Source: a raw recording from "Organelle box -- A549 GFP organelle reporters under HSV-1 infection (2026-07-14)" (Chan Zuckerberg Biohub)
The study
Live A549 human lung adenocarcinoma cells, each well carrying one GFP-tagged organelle marker, were left uninfected or infected with mCherry-tagged herpes simplex virus 1 (HSV-1) at MOI 3 and imaged on a spinning-disk confocal. This field is from infected well D3. Top left: GFP reporter, archived as ATG101 (autophagosome formation sites); the name is doubtful, since the pattern matches EDC4 (P-bodies) on other plates and two lines may have been swapped. Top right: label-free phase, one plane. Bottom left: viral mCherry, which fills infected cells, one plane. Bottom right: Hoechst (DNA), one plane. Scale 0.351 µm per pixel.

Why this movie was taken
It is one of 32 infected fields (wells C3, D3) with this marker, alongside 18 uninfected fields (A3, B3), collected to follow organelle reporters with and without infection. It was not chosen for what it shows. There are only 6 frames, at 0, 3, 6, 9, 12 and 15 h after virus addition, so cells can move, divide or detach unseen. GFP is a maximum projection that may not span the whole cell depth. Fluorescence is reduced in size, with gamma 0.7 and fixed contrast; bright parts can saturate. Bleaching, drift and focus are uncorrected.

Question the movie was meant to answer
Do the GFP pattern, cell shape, nuclear DNA stain and viral mCherry change over 15 h after virus addition, and if so, when and in which cells?

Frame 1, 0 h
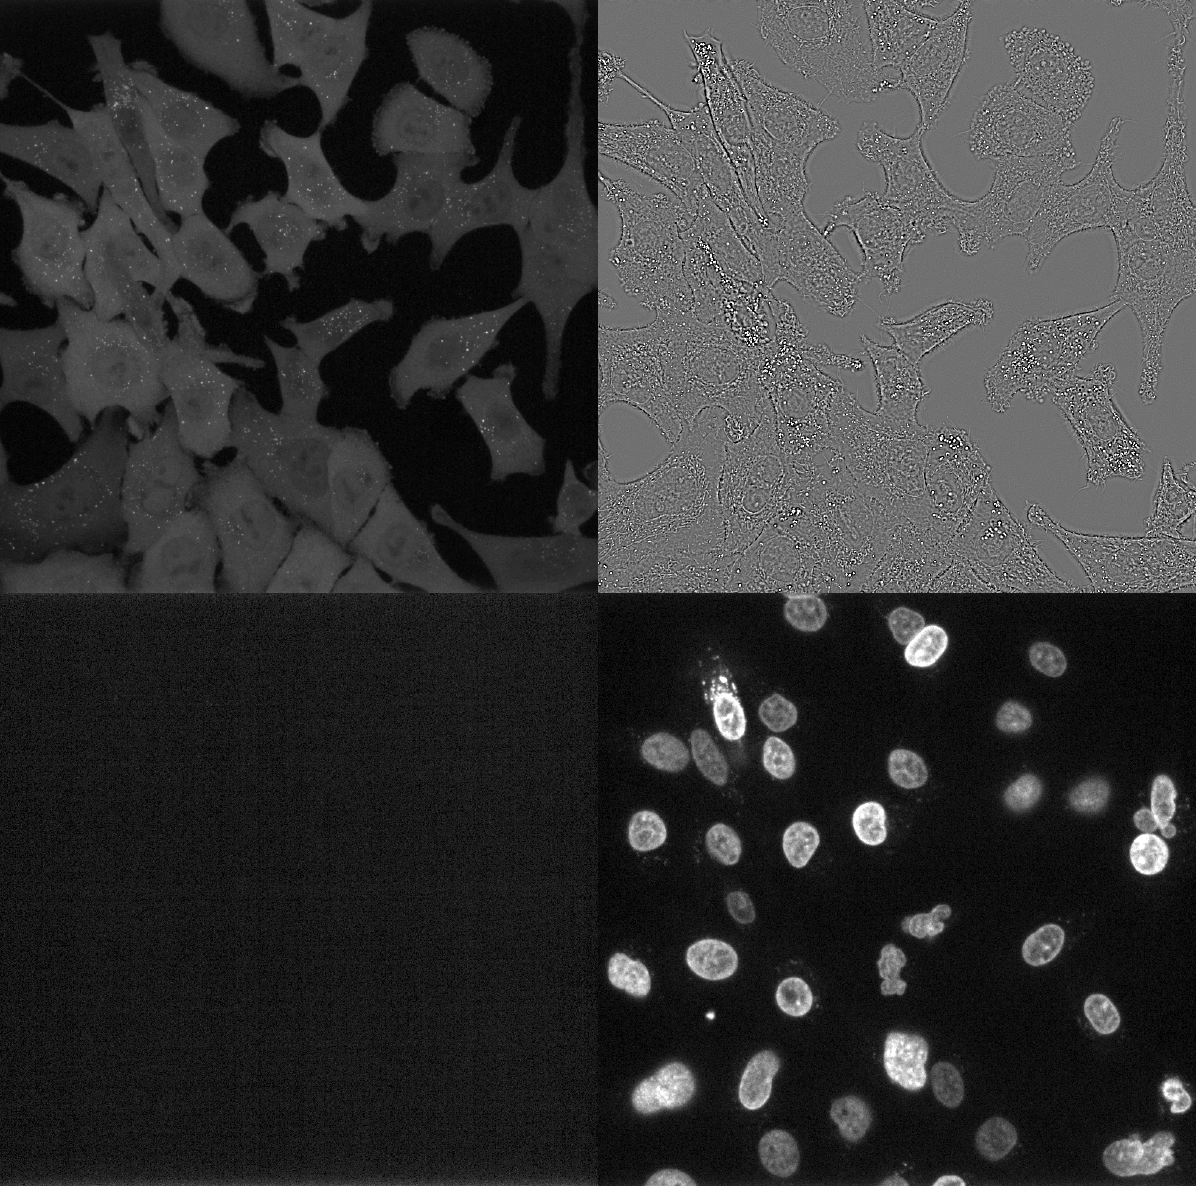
These A549 cells, an epithelial line from a lung adenocarcinoma, are about to show how a host cell changes as HSV-1 takes over its nucleus. From other work, the capsid travels along microtubules to a nuclear pore and injects its DNA. Viral genes then switch on in waves, and replication compartments grow in the nucleus, pushing host chromatin aside. At MOI 3, about 95% of cells should receive at least one infectious particle, though not in synchrony.

At 0 h no cell has detectable viral mCherry, as expected before the virus has made its proteins. The cells are flat, spread and attached, touching in patches with open gaps between them. Most carry small GFP puncta over a diffuse cytoplasmic pool, in numbers that vary from cell to cell. The puncta could be autophagosome formation sites or P-bodies, where mRNA is stored and decayed; HSV-1 is known to interfere with both autophagy and host mRNA stability.

Most nuclei are smooth ovals with textured chromatin, but several are lobed or accompanied by small DNA bodies, probably micronuclei from faulty divisions in this aneuploid line. One bright nucleus has Hoechst-positive specks clustered beside it, possibly dye in lysosomes or ingested debris. These irregularities precede any viral expression, so they are the baseline.

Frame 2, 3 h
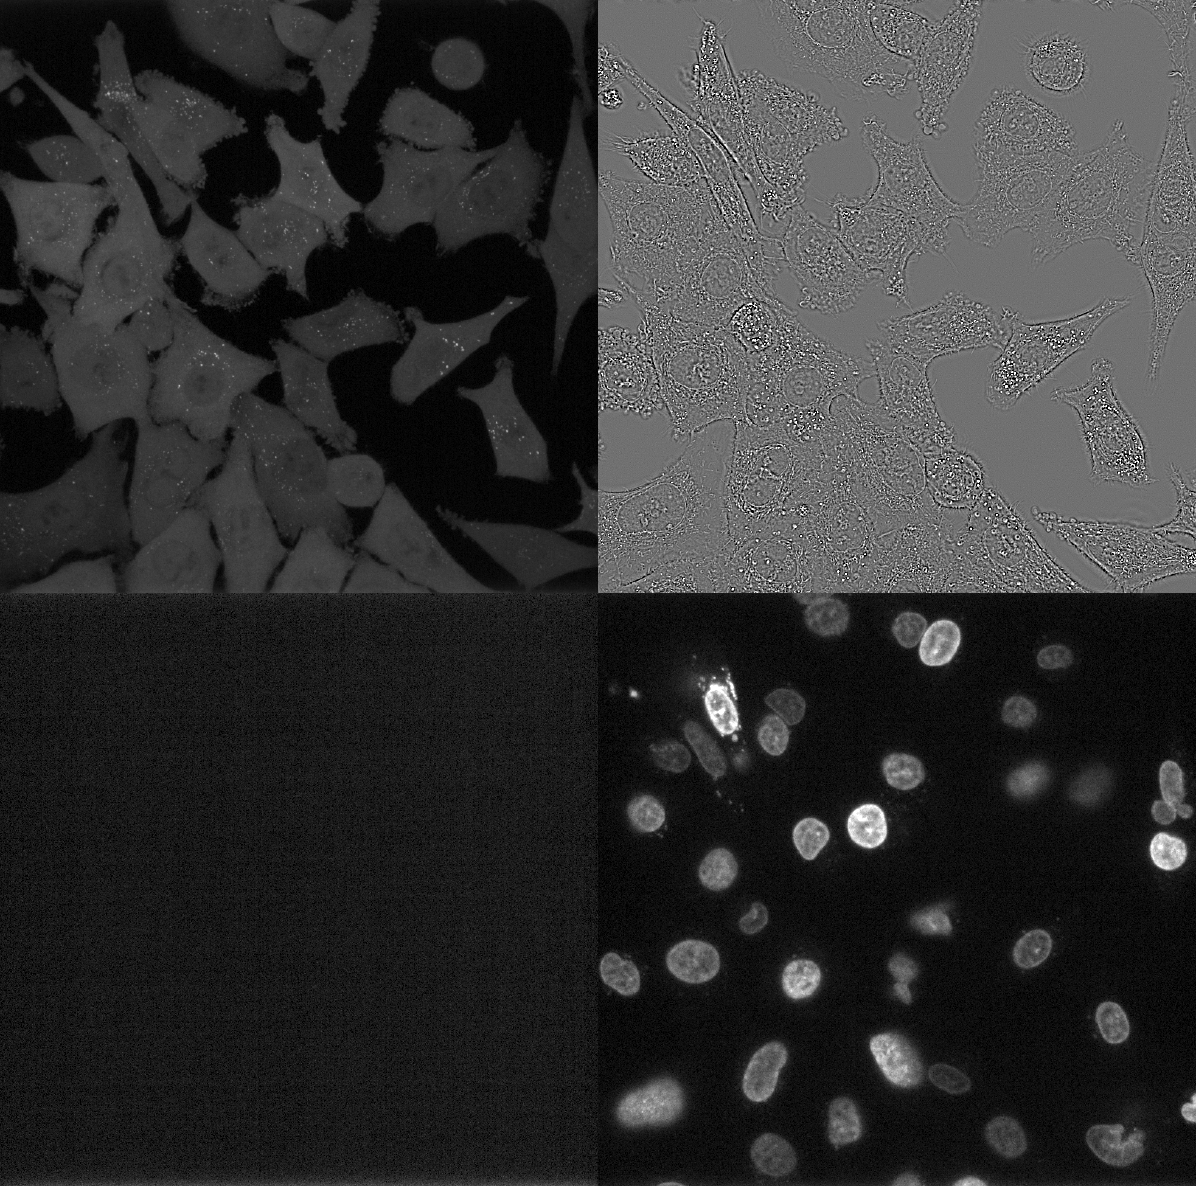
Viral mCherry is still undetectable at 3 h, so infection is either absent or too early to report here. In other HSV-1 work, immediate-early and early genes are already active by this time, and a silent reporter does not exclude entry.

Most cells stay spread and have crawled or reshaped, but at least three are now compact: two that have rounded up, one isolated in the open gap and one in the lower patch, and a small granular one, already narrow at 0 h, among its neighbours. Their Hoechst shows interphase-like nuclei, some with faint interiors and a visible rim and one indented into a crescent, rather than condensed chromosomes, which argues against mitosis. Uninfected fields gain cell cover over these 3 h, whereas cover here slips from about 69% to 67%, so an effect of the virus or its inoculum is likelier than ordinary detachment, though a silent reporter cannot show which cells are infected.

The two larger rounded cells have mostly diffuse GFP with few puncta, perhaps partly because their thicker bodies escape the projection. Spread cells keep puncta, brighter in a few. Several nuclei look dimmer or blurred, which focus and bleaching could explain.

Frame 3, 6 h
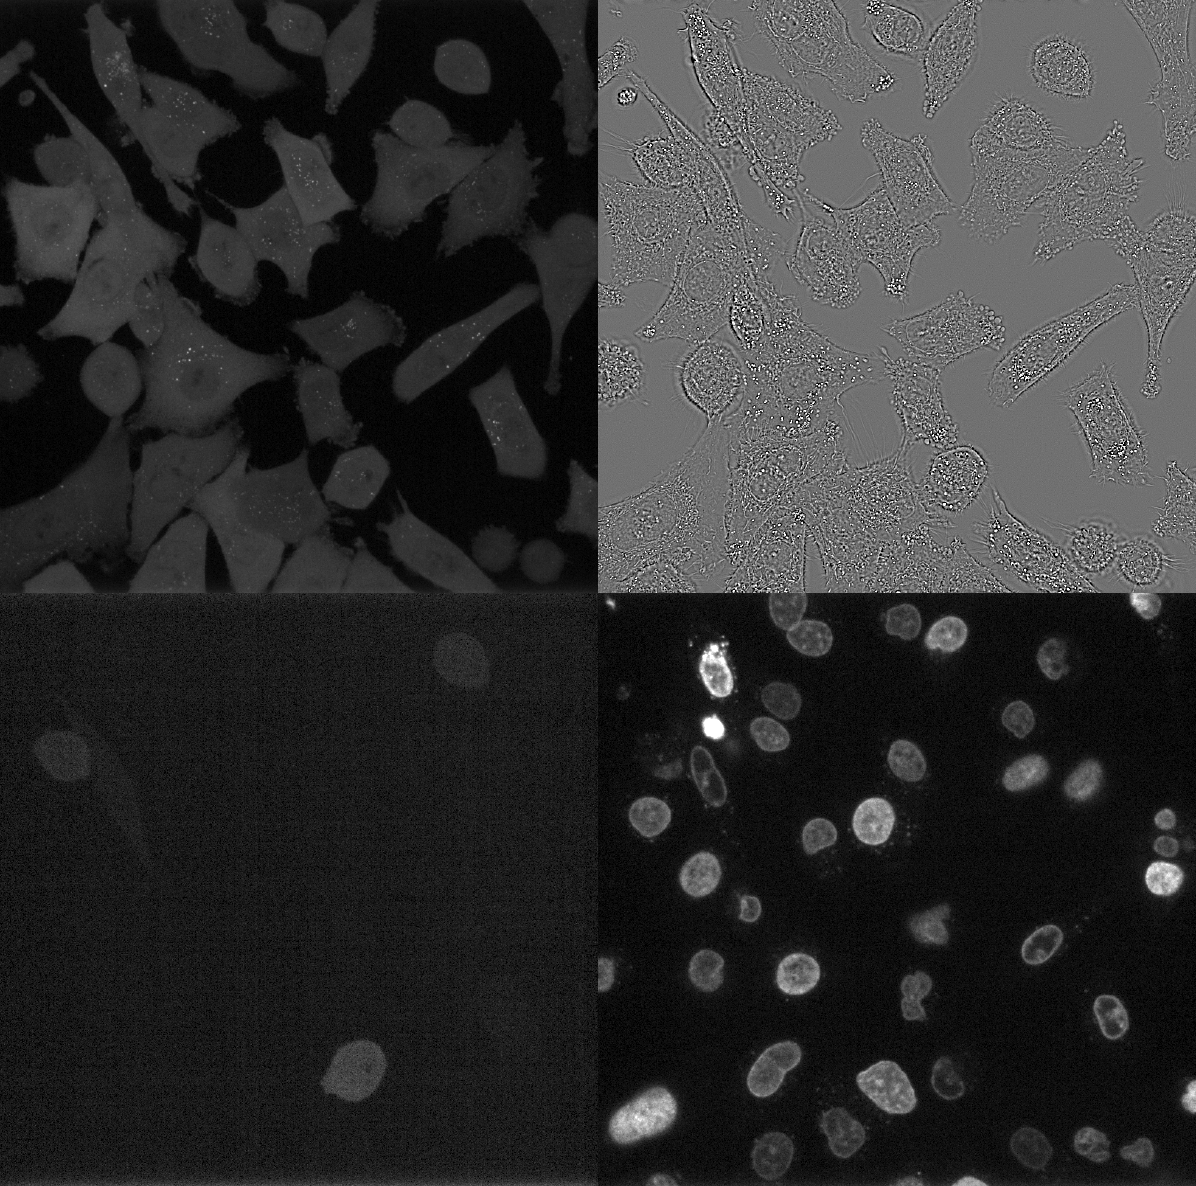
Viral gene expression is now detectable, with mCherry in five cells: three rounded ones, faintly a long thin cell, and barely a spread angular cell at the edge of the open gap. Two of the rounded cells had already drawn in at 3 h, so virus-driven loss of adhesion is now the better explanation for those two. The small granular cell still lacks clear signal.

Infection is probably wider than mCherry shows. The thin cell, the barely positive angular cell and its elongated, mCherry-negative neighbour beside the gap have nuclei with dark interiors and chromatin at the rim. The latter two were more evenly filled at 3 h, and uninfected nuclei stay filled at this age. This fits replication compartments displacing host chromatin, in the elongated cell before enough reporter accumulates.

The cell sheet is opening: cover has fallen to about 60% while uninfected fields keep filling in. Another formerly spread cell has rounded without detectable mCherry. Two small round cells now stand where one spread cell with a notched nucleus lay, possibly after an unseen division. A compact, saturated DNA body near the speckled nucleus may be a dying cell. Many spread cells keep GFP puncta, though some look weaker; the mCherry-positive cells have few.

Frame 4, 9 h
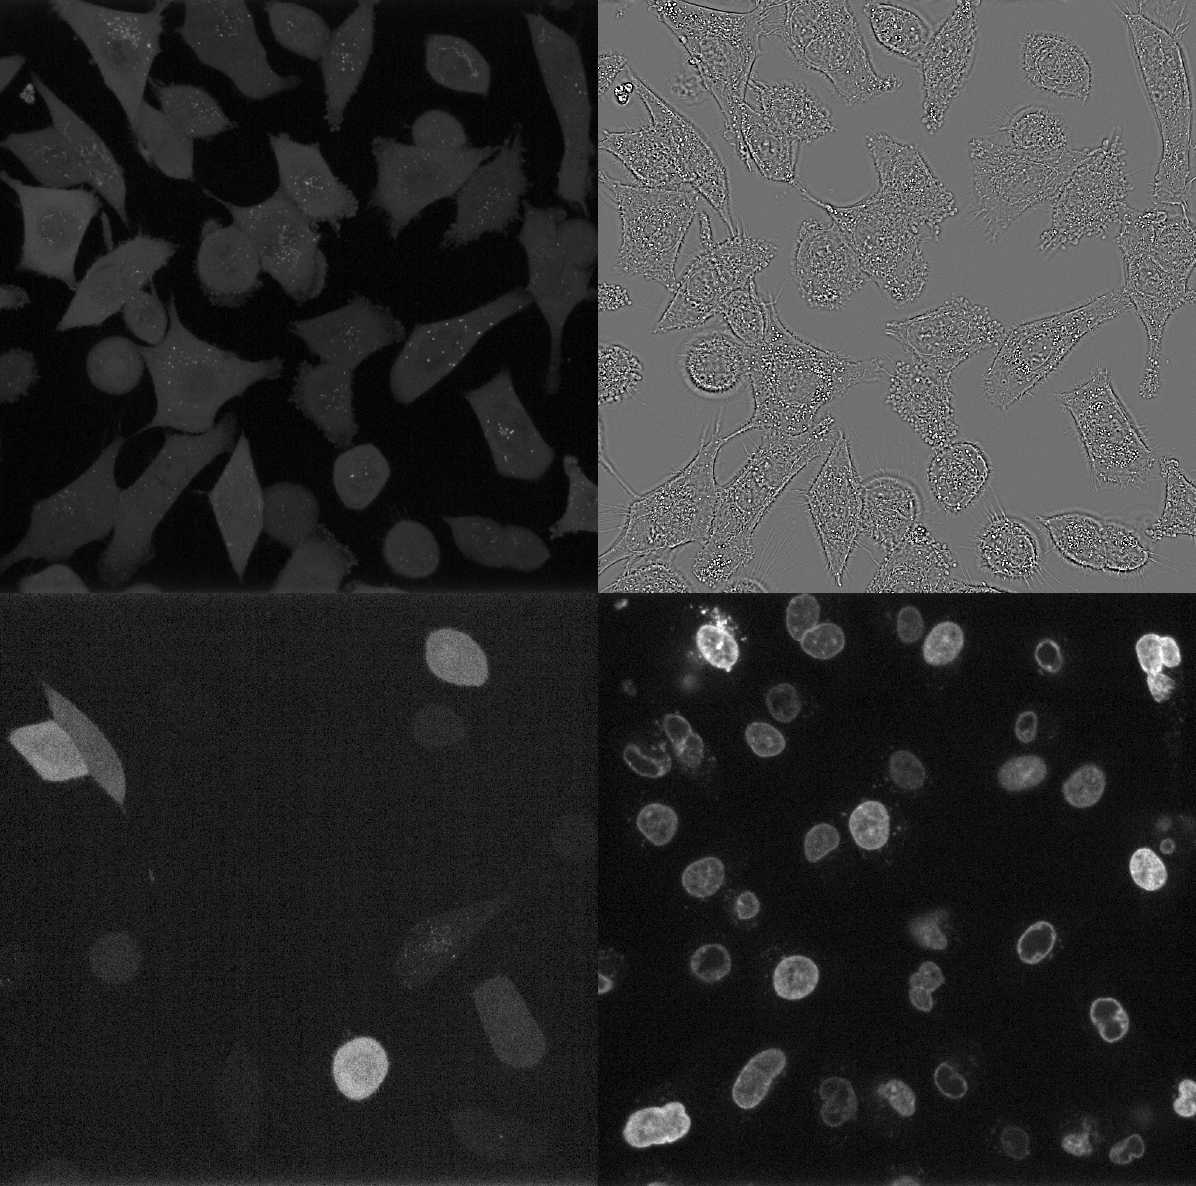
Viral gene expression is rising and spreading, with roughly 14 cells now positive. mCherry has brightened strongly in the first rounded cells and the thin cell, more moderately in the angular cell beside the gap, and appeared faintly in about nine others. The elongated cell whose nucleus had hollowed without reporter at 6 h is now positive, supporting the idea that replication compartments form before enough reporter accumulates; fine mCherry speckles already lie over its nucleus. The round cell that lacked reporter at 6 h is also positive, and its nucleus has hollowed. In the bright cell at the top of the gap, patchy chromatin has become a small rim around a dark centre. Many spread neighbours keep filled nuclei without clear mCherry, so infection remains asynchronous.

Cells are losing spread area across the patch: cover is down to about 54%, whereas uninfected fields are closing their gaps. Rounding is still not a one-way path for each cell, because one strongly positive round cell has become angular again.

GFP puncta persist in positive spread cells, so reporter expression does not by itself abolish them. The bright top cell instead shows a GFP arc near its nucleus, perhaps redistributed protein. The saturated DNA body is gone, probably detached.

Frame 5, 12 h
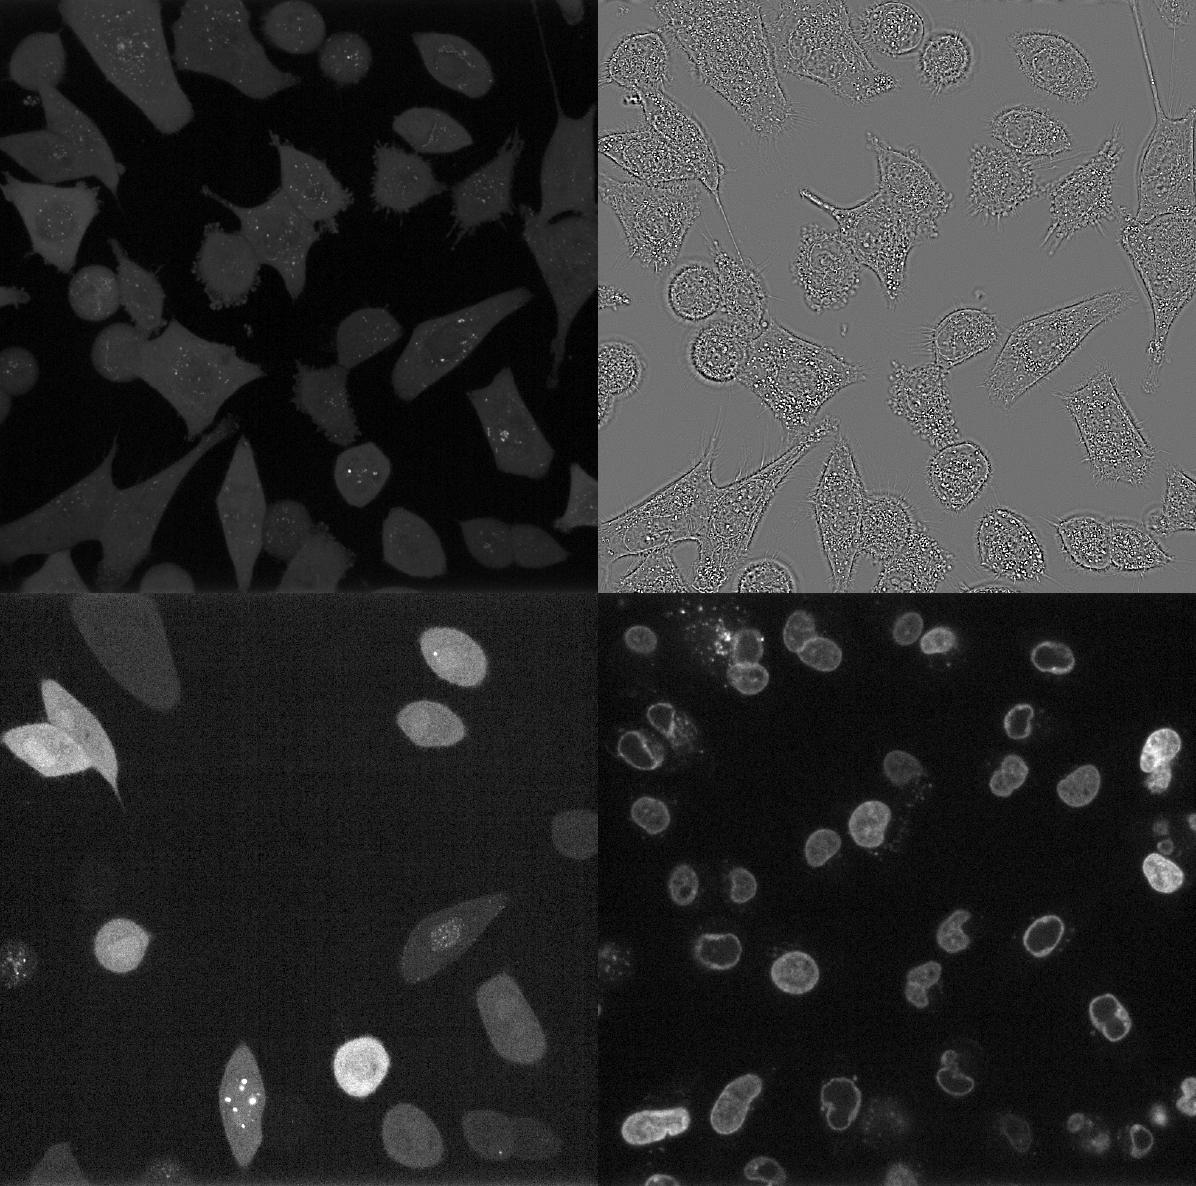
Viral gene expression has spread and intensified. mCherry is now strong in the small cell near the top of the gap and in the round cell beside the large central spread cell, both faint at 9 h. It is newly clear in several others, including the large upper cell. There, two separate, ordinary-looking nuclei lie beside the Hoechst specks where one bright nucleus stood, and two neighbours seen at 9 h are gone. HSV-1 glycoproteins can fuse cells, so a fused cell is possible, but movement or a focus change could also explain it. Several positive nuclei have larger dark interiors with chromatin pressed to the rim, consistent with growing replication compartments.

mCherry forms discrete foci over the hollow nucleus of a spindle cell, while the finer speckles over the elongated cell's nucleus, sparse at 9 h, are denser. These may be viral protein gathering at replication or assembly sites, but the tagged protein is not specified.

The brightest round cell, with only a couple of visible GFP puncta at 9 h, now has a few larger, brighter ones, so strong infection need not mean few puncta. Coalescence or stress-induced assembly could explain this.

Cell cover shrinks further, to about 47%. Two formerly spread cells have rounded with little or no mCherry, while one newly positive round cell has elongated, so in single cells rounding still tracks the reporter poorly.

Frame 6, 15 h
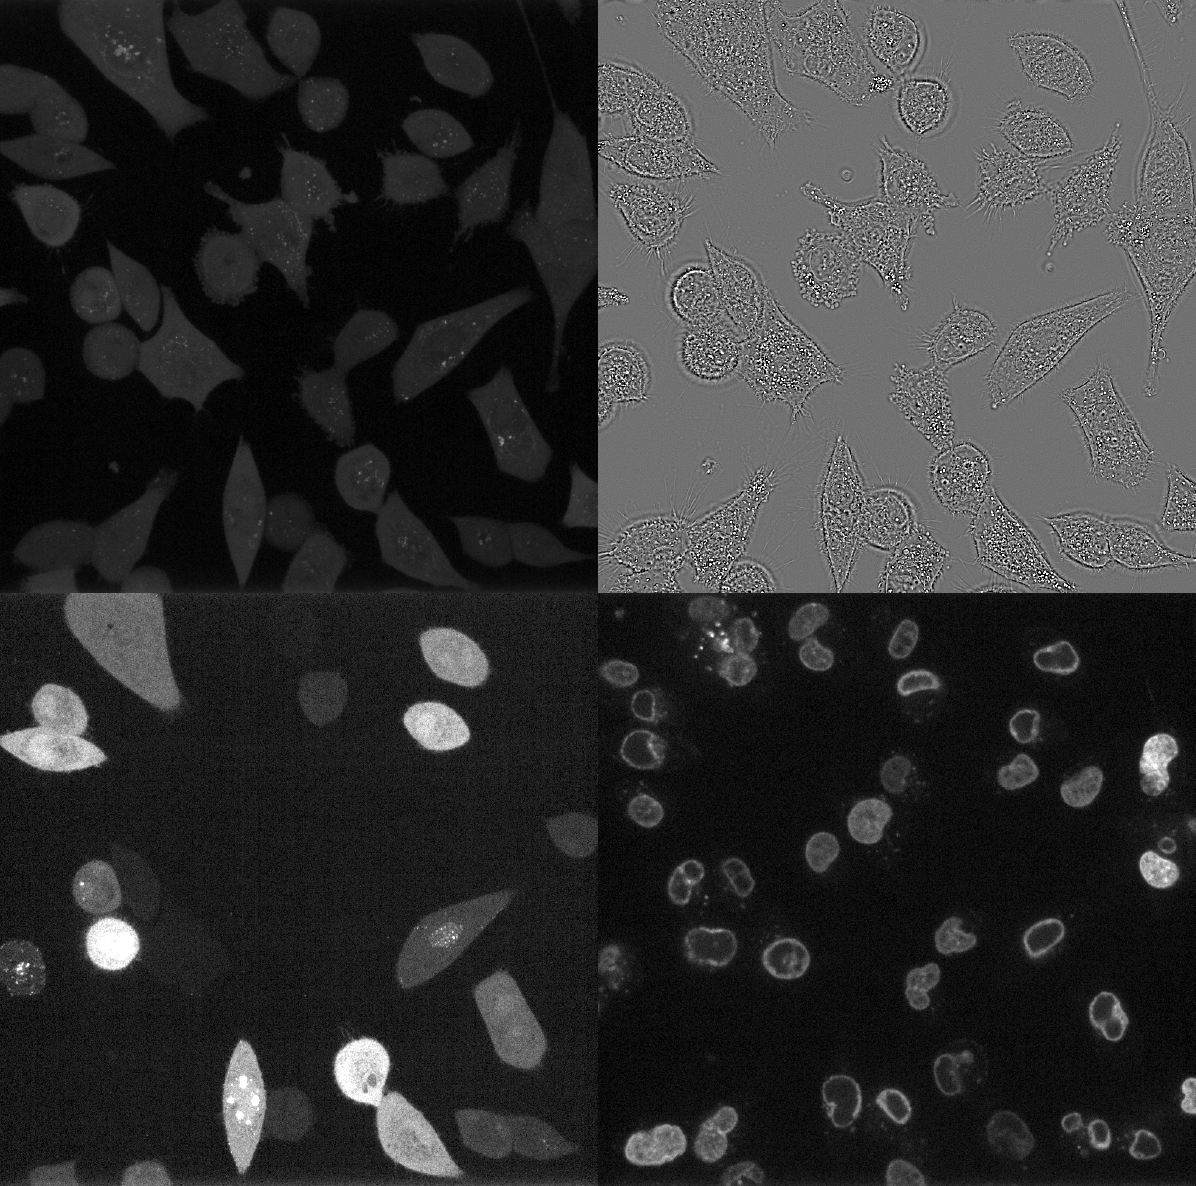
Infection is still reaching new cells at 15 h, and chromatin is again displaced around the time the reporter appears. The two round cells near the top and the large central spread cell had largely filled nuclei and no clear mCherry at 12 h; the central cell's narrow neighbour was already beginning to hollow. Now all four have dark nuclear interiors with chromatin at the rim and mCherry that is faint to moderate. This fits replication compartments forming early relative to reporter accumulation. The round cell beside the bright one is clearly positive, with one mCherry focus.

In cells already expressing, viral protein keeps accumulating: the bright round cell is saturated, and the spindle cell's nuclear foci look larger, perhaps by growth or fusion. About two in five cells remain without clear mCherry, most with filled nuclei, so they may be uninfected, delayed or resistant. They too have lost area: cover is now about 43%, against 80–90% in uninfected fields of the same age.

GFP puncta lie in a tight cluster by the nuclei of the large upper cell, partly over its Hoechst-positive specks, so some may be lysosomal or autofluorescent. The bright cell's few large puncta are now smaller and more numerous, so coalescence, if real, did not last. One positive cell rounded while another elongated, so shape remains a poor guide to reporter.

